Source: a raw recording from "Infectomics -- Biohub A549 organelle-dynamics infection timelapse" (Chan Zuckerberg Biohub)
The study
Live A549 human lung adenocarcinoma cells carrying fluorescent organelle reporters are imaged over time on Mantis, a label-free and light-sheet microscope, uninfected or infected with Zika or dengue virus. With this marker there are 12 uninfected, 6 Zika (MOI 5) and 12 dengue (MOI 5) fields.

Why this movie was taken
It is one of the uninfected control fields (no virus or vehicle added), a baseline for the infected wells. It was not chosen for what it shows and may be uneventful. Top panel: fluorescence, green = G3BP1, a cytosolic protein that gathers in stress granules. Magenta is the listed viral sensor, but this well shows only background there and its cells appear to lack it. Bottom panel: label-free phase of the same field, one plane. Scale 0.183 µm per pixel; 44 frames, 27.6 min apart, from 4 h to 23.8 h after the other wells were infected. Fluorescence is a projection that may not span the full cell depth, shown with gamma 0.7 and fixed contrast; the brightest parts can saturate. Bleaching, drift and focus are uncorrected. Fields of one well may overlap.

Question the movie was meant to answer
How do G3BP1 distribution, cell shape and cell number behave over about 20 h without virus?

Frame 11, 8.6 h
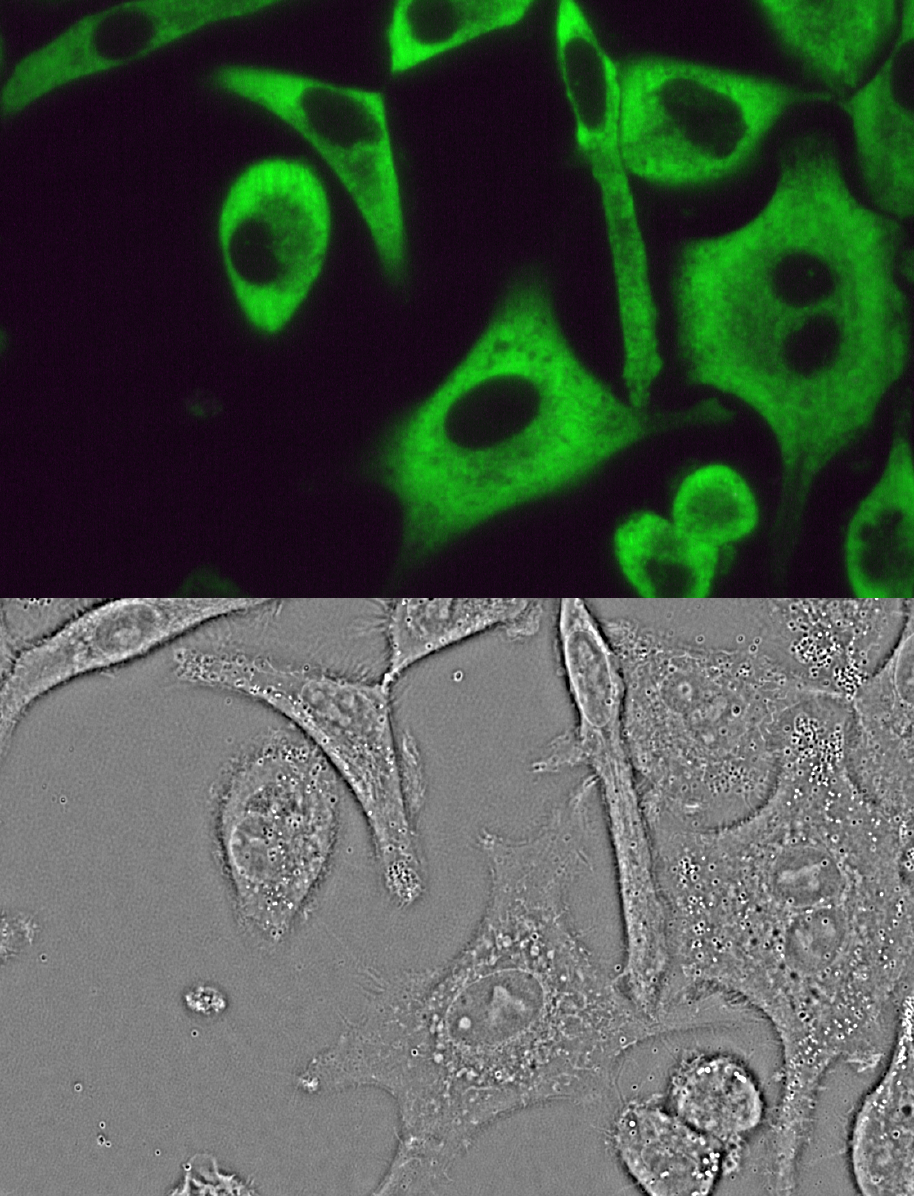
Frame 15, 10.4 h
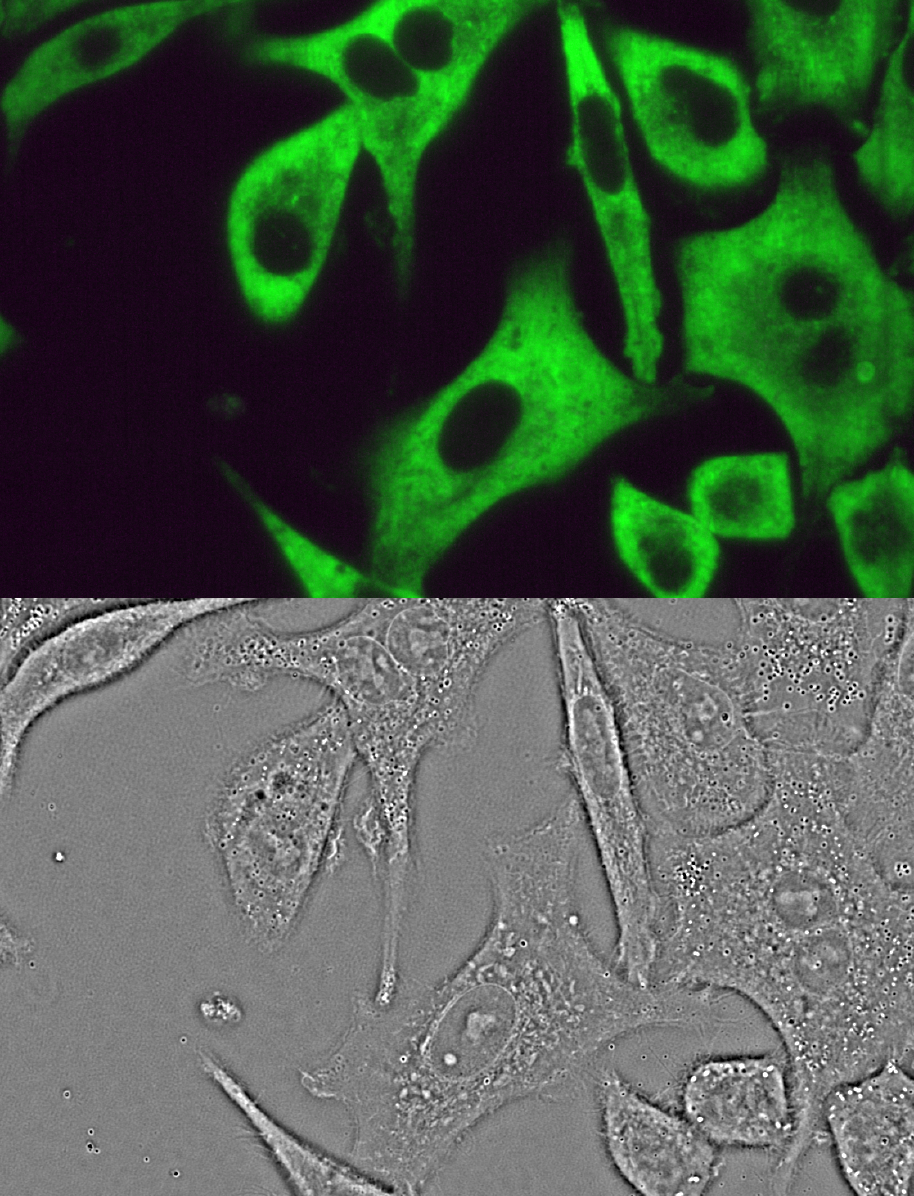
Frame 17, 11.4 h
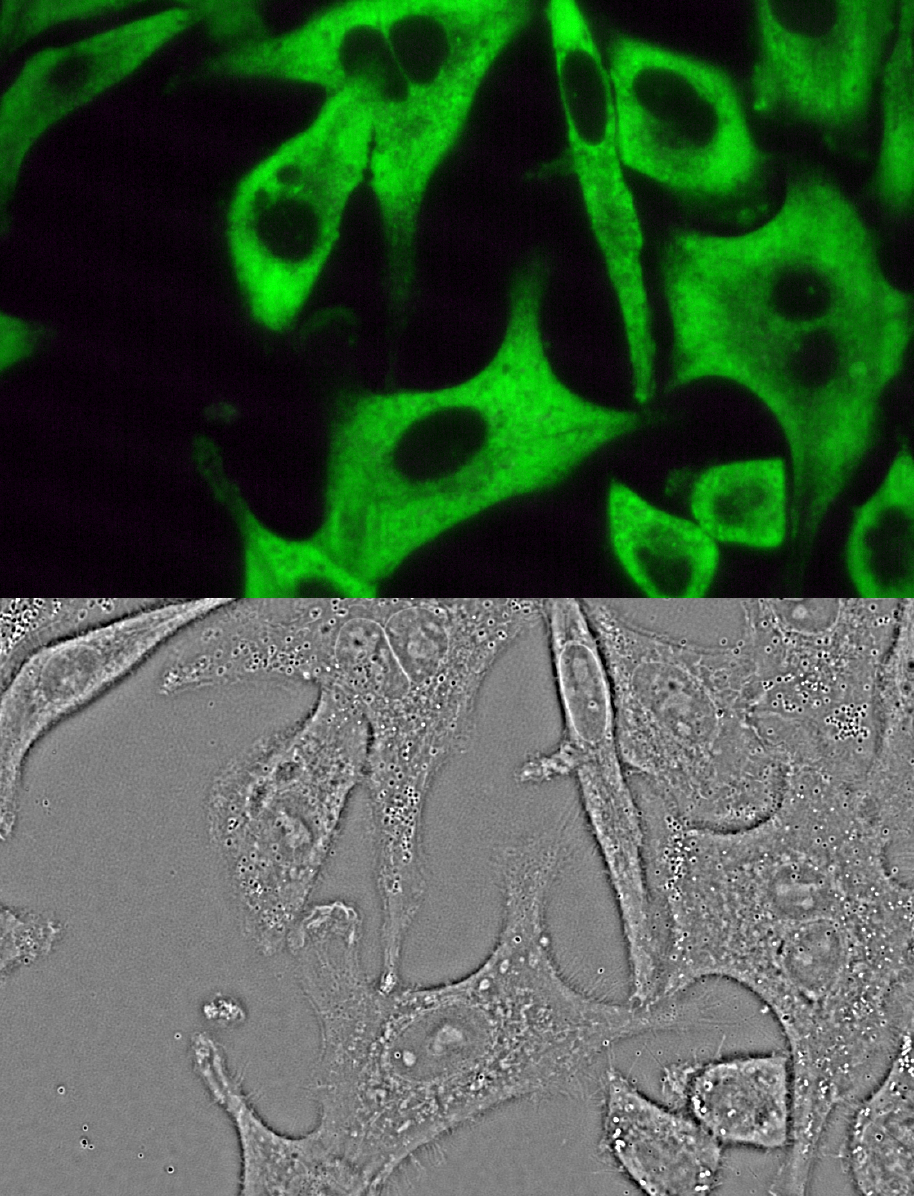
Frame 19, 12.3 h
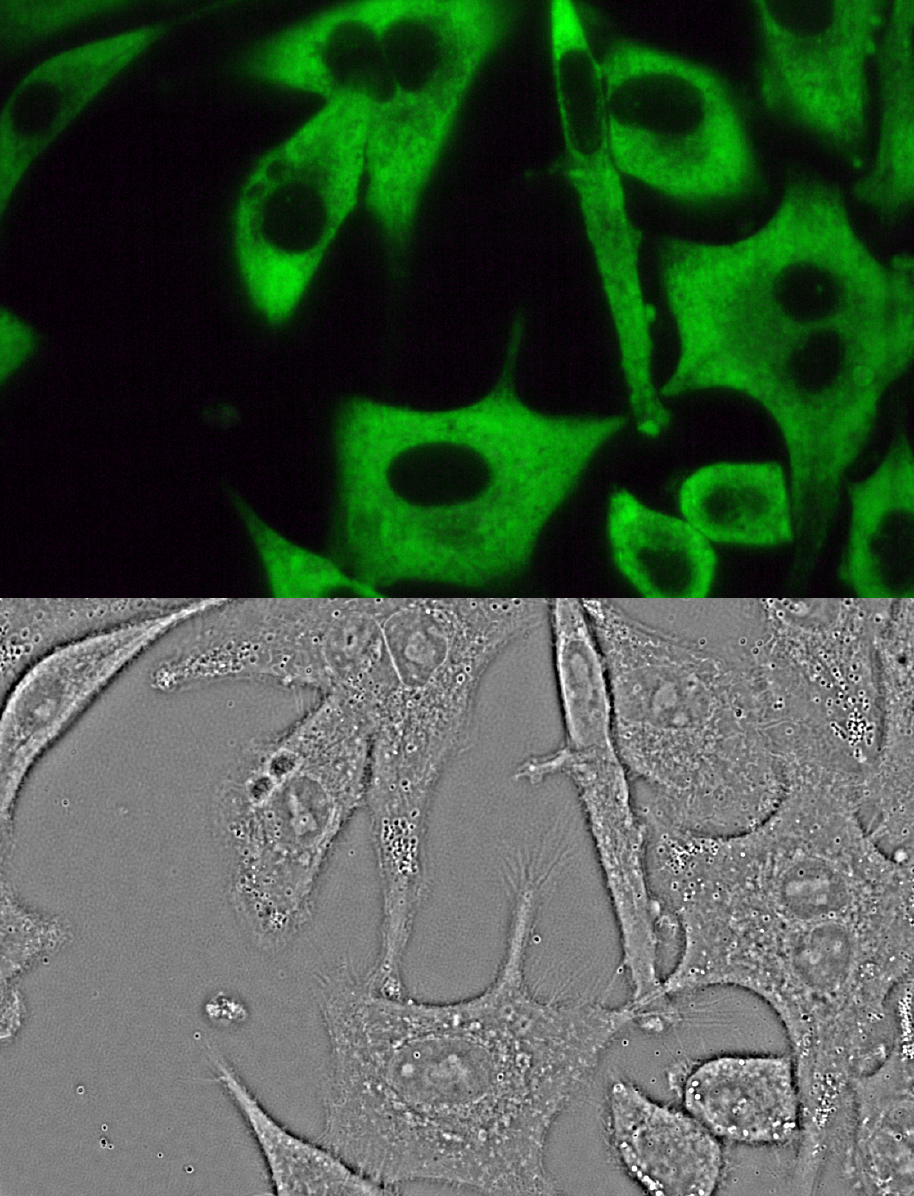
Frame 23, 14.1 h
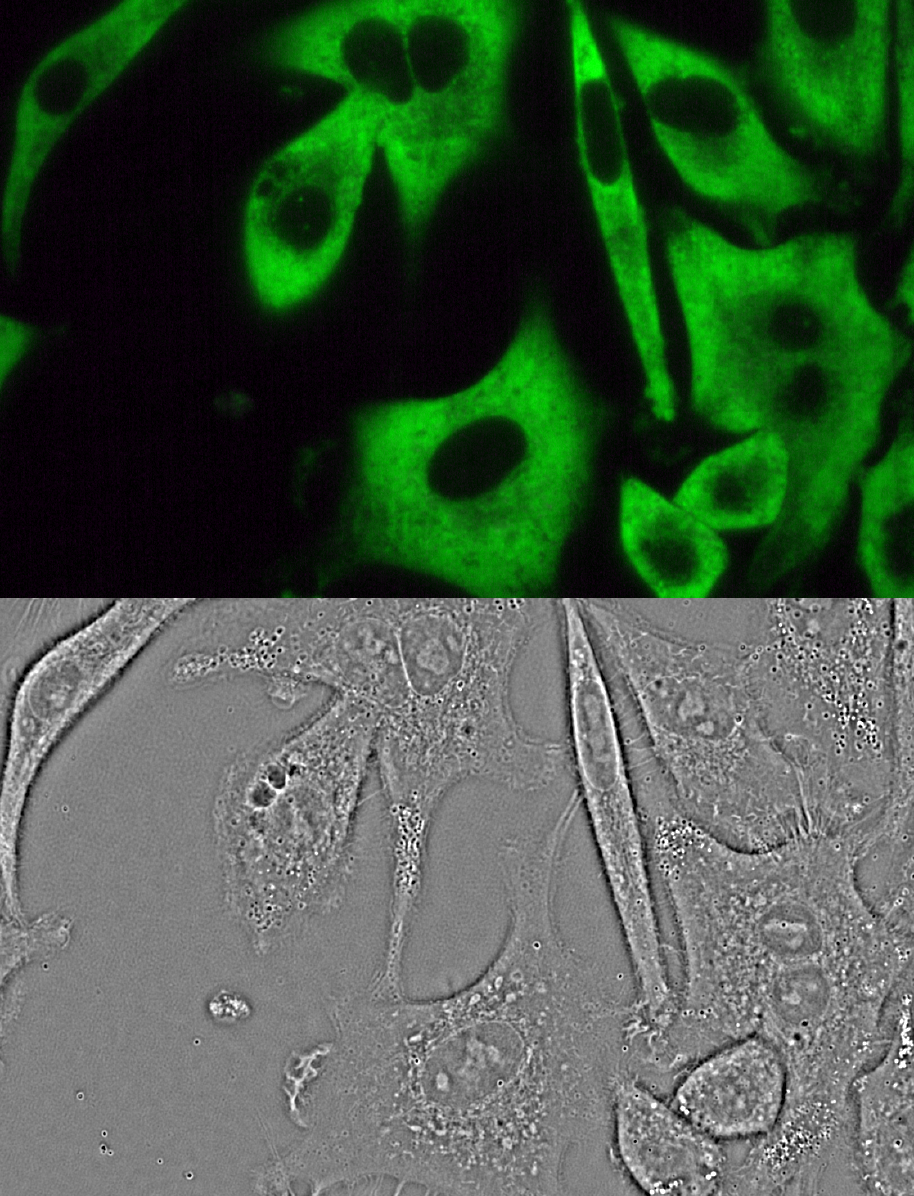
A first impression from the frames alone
Sister cells rejoin about 2-3 h after dividing and stay as an apparent binucleate cell. Seen: two daughters are separate at 7.7 h and meet only at a narrow point at 8.6 h. By 10.4 h their nuclei lie side by side in apparently continuous G3BP1, and they turn as a pair until 23.8 h. The line between the nuclei ends where the nuclei end and does not reach the cell edge. Known: furrows can regress when abscission fails. Inference: this is late regression after substantial respreading, giving a second binucleate cell in a small field that already holds one. One sister sliding over the other would look similar.

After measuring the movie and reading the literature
Divided sister cells appear to merge again
In one well of uninfected human lung cancer cells, sisters from about 3 of 11 followed divisions, one in each of three fields, pulled apart and then came back together within about two hours into what looks like a single cell with two nuclei, though no membrane marker was available to prove it.

The tests that would prove one shared cell, namely z-resolved G3BP1, a membrane marker and bleaching, cannot be run here. What follows is a clear observation with an inferred cause.

A triangular A549 cell in an uninfected field reaches metaphase at 7.2 h and gives two daughters at 7.7 h. By 8.1-9.1 h they have respread, re-formed nuclei, and touch only through a thin stalk with a bright phase-dense dot. The neck then opens from that stalk: nothing above threshold at 9.1 h, 7 µm at 9.5 h, 25 µm at 10.4 h. The nuclei close from about 25 to about 10 µm and stay pressed together, turning as a pair, to 23.8 h. The bright phase line between them ends where the nuclei end.

Two measurements caution against certainty. An unrelated cell touching the pair also shows unbroken G3BP1 (1.15-1.43 of cytoplasm), yet later withdraws and divides. And G3BP1 in the two halves did not even out; in a second field it diverged. A fluorescence projection can hide a thin border, and phase is a single plane, so projection could turn a tight overlap into an apparent join. It could not by itself make the separation, the persisting stalk, or the nuclei drawing together. Sampling every 27.6 min also hides the moment of joining. I put late regression of cytokinesis at about 80% and overlapping sisters at about 14%.

Comparable rejoining occurs once in each of the two other B1 fields. In one, a mononucleate cell's sisters are separated by a gap for three frames, then form a binucleate-looking cell lasting to the end. In the other, a giant binucleate cell divides into three; two merge while the border to the third remains, showing that real borders can be resolved. By eye, about 3 of 11 followed divisions end this way, 2 of about 10 bipolar and 1 of 1 tripolar. All come from one well; the binomial interval is about 6-61%. One dengue field showed 0 of about 3; the B4 fields could not be scored.

The phenomenon is known. The nearest paper opened, PMC4891019, shows asbestos-treated cells rejoining after 3 h or more, including two of three daughters after tripolar division. Human hepatocytes do it untreated. Spontaneous failure in two other cancer lines was 0.3-0.4%. What remains new is the untreated A549 setting and a possibly high rate resting on three events. The cause is untested.

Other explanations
1. One sister slides over or tightly against the other without joining (about 14%). For: lone-cell contact reads as continuous; halves do not equalise; one phase plane could miss a thin border. Against: the lone-cell contact shows a partial border in phase and dark slits, and that cell leaves; the sisters show no border outside the nuclear seam, one outer outline, nuclei abutting without overlapping and turning together; in other3 one pair's border vanishes while the third sister's persists.
2. Complete abscission followed by true membrane fusion (about 5%). For: in other3 and other5 a clear gap lies along most of the interface just before joining. Against: in the main movie the widening begins at a persisting stalk; elsewhere a thin bridge could be missed.
3. Artefact of focus, drift, saturation or splicing making the whole event (about 1%). Both channels agree over many frames. The projection creating a false join is covered under rival 1.
4. Light stress or the reporter raising the failure rate: concerns cause, not what happened; untestable here because there is no unilluminated or untagged control.

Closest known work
Nearest: PMC4891019 (opened). Time-lapse of RPE-1 and LC-HK2 cells given chrysotile asbestos: about 20% of mitoses regress after 4-16 h in cytokinesis; in some the bridge seemed resolved and daughters approached and fused; a caption describes fusion after 3 h and 7 h, and three-way divisions in which two daughters fuse, as in our other3. Differs: fibre-treated, other lines; control cultures are described with ordinary cytokinesis.
PMC11090133 (opened): untreated human hepatocyte organoids; 5-8% of M phases are endomitosis, with midbody formation then regression. Same course without a toxic agent; different cell type, regulated process.
PMC6721694 (opened): heat-stressed MGC-803 and MCF-7; spontaneous cytokinesis failure in controls about 0.3-0.4%; cites irradiated HeLa sisters retracting along a bridge.
PMC5438690 (opened in part): tumour-spheroid cells seen in anaphase that end binucleate.
PMC4910772, PMC5355243, PMC3071733: not opened, openings only; fibre-induced binucleation or multipolar division.
What is left as new: only the setting (untreated A549 reporter cells) and a possibly high frequency resting on 3 events. No untreated A549 report surfaced in one search, which is weak evidence of absence.

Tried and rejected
- G3BP1 continuity as sole proof of a shared cell: rejected, since the lone-cell contact passes it (1.15-1.43).
- Equalisation of cytoplasmic G3BP1: did not support mixing (main 0.70-1.18 after joining; other5 rose from 1.15-1.52 to 1.73-2.17). Thickness confounds it, so I do not treat it as exclusion.
- Watershed border-to-flank ratio: no usable line pixels in most main-movie frames, and poor nuclear masks. Its unrestricted bottleneck also gave 1.12, 0.98, 0.58, 0.38, 0.36 and 0.81 for the separate third sister of other3 (frames 26-30, 32); the first two and last would read as joined. Restricting the path to the pair's neighbourhood gave 0.30-0.56.
- Neck width after frame 16: includes the lone cell.
- Rate comparison with infected or B4 wells: not possible.

